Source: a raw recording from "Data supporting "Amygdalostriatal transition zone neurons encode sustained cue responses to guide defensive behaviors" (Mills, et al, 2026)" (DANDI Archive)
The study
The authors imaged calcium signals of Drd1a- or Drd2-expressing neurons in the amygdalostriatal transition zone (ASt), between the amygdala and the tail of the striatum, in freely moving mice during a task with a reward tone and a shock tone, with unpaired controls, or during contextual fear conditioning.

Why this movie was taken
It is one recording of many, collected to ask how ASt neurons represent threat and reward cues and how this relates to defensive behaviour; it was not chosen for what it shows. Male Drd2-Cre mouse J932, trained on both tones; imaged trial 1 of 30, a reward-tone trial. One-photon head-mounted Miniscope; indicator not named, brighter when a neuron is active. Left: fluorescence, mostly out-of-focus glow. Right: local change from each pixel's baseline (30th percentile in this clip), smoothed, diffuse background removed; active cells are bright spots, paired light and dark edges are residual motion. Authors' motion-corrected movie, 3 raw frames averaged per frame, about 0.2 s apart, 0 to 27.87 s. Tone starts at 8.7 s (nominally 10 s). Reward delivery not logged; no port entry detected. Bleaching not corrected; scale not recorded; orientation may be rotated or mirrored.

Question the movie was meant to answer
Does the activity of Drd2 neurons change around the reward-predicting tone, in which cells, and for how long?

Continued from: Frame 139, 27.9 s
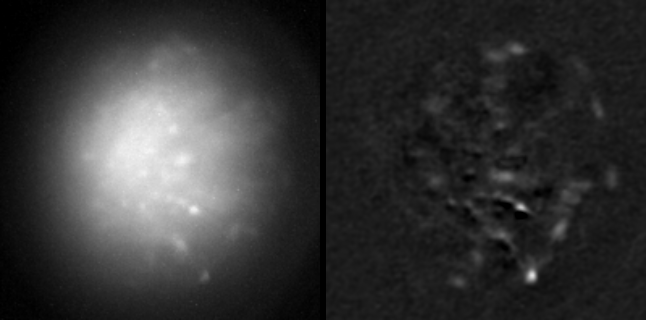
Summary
Drd2 neurons here are probably mostly GABAergic projection cells, held below threshold until excitatory inputs converge. Spiking lets calcium in, and the signal then halves over about 1 to 7 s, depending on the cell, as spiking thins, calcium is cleared and the indicator unbinds. Before the 8.7 s tone, single neurons fired in staggered episodes. One, mostly silent until 7.9 s, and another at the top of the field, from 8.3 s, began climbing before the tone. A lower-cluster cell switched on in the 8.7 s frame, a cell at the very top rose from 9.1 s and a broad source from 9.9 s. The broad source, which had also fired at 0.6 s, fired again at 13.5 s, and the previously silent neuron at 16.2 s. Two cells started together at 20.2 s; a neuron active near 6.7 s fired again from 20.6 s; a top pair, including the pre-tone top cell, fired by 25.4 s; and a lower-edge cell rose by 27.9 s. Tissue shifts, marked near 5.9, 9.3, 13.3, 20.2 and 26.7 s, mimicked or distorted some signals.

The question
This movie answers it only partly. No population-wide rise or fall follows the tone, and clear onsets came at about one per second both before it and in the 2 s after. Two cells are the best candidates. The lower-cluster neuron jumped in the onset frame (8.7 s), peaked by about 9.2 s and halved by about 12 s; 0.2 s frames cannot show which came first. The very top neuron rose from 9.1 s, peaked at 12.1 s, took about 4 s more to halve and had not fired earlier in the clip. The broad source (9.9 s) also fired uncued, and the previously silent and top neurons started 0.8 and 0.4 s too early. One trial cannot separate responses from coincidence, and without a logged reward or port entry, later activity cannot be tied to reward.

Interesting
1. The two candidates have different shapes: a sharp burst at onset and a slow climb lasting through much of the tone. They could carry onset and sustained cue signals, or be chance (low confidence). Align both cells' motion-corrected traces to the reward and shock tones across all 30 trials, against shuffled onset times.

2. Nearby neurons often fired in close sequence, as in the lower cluster at 3.0 to 7.3 s and the top cells at 8.3 to 9.5 s and 22.6 to 25.4 s. In other striatal imaging, co-activity is greater among nearby neurons and probably reflects shared excitatory input (PMC12844889); crowding could also explain it (low confidence). Compare lagged correlations with distance against time-shuffled data after motion and background correction, then stimulate single cells.

3. Both strong bursts of the previously silent neuron (7.9 and 16.2 s) came close to spells of faster body movement (37 camera pixels/s at 8.4 to 9.8 and 16.8 to 18.2 s), but it was quiet in an equally fast spell at the start, and the tissue shifts at 20.2 and 26.7 s came while the body was nearly still (low confidence for a movement link). Its slow fade, still in progress at 27.9 s, does not show a lasting change of state. Regress its trace on body speed, head acceleration and tone across trials.

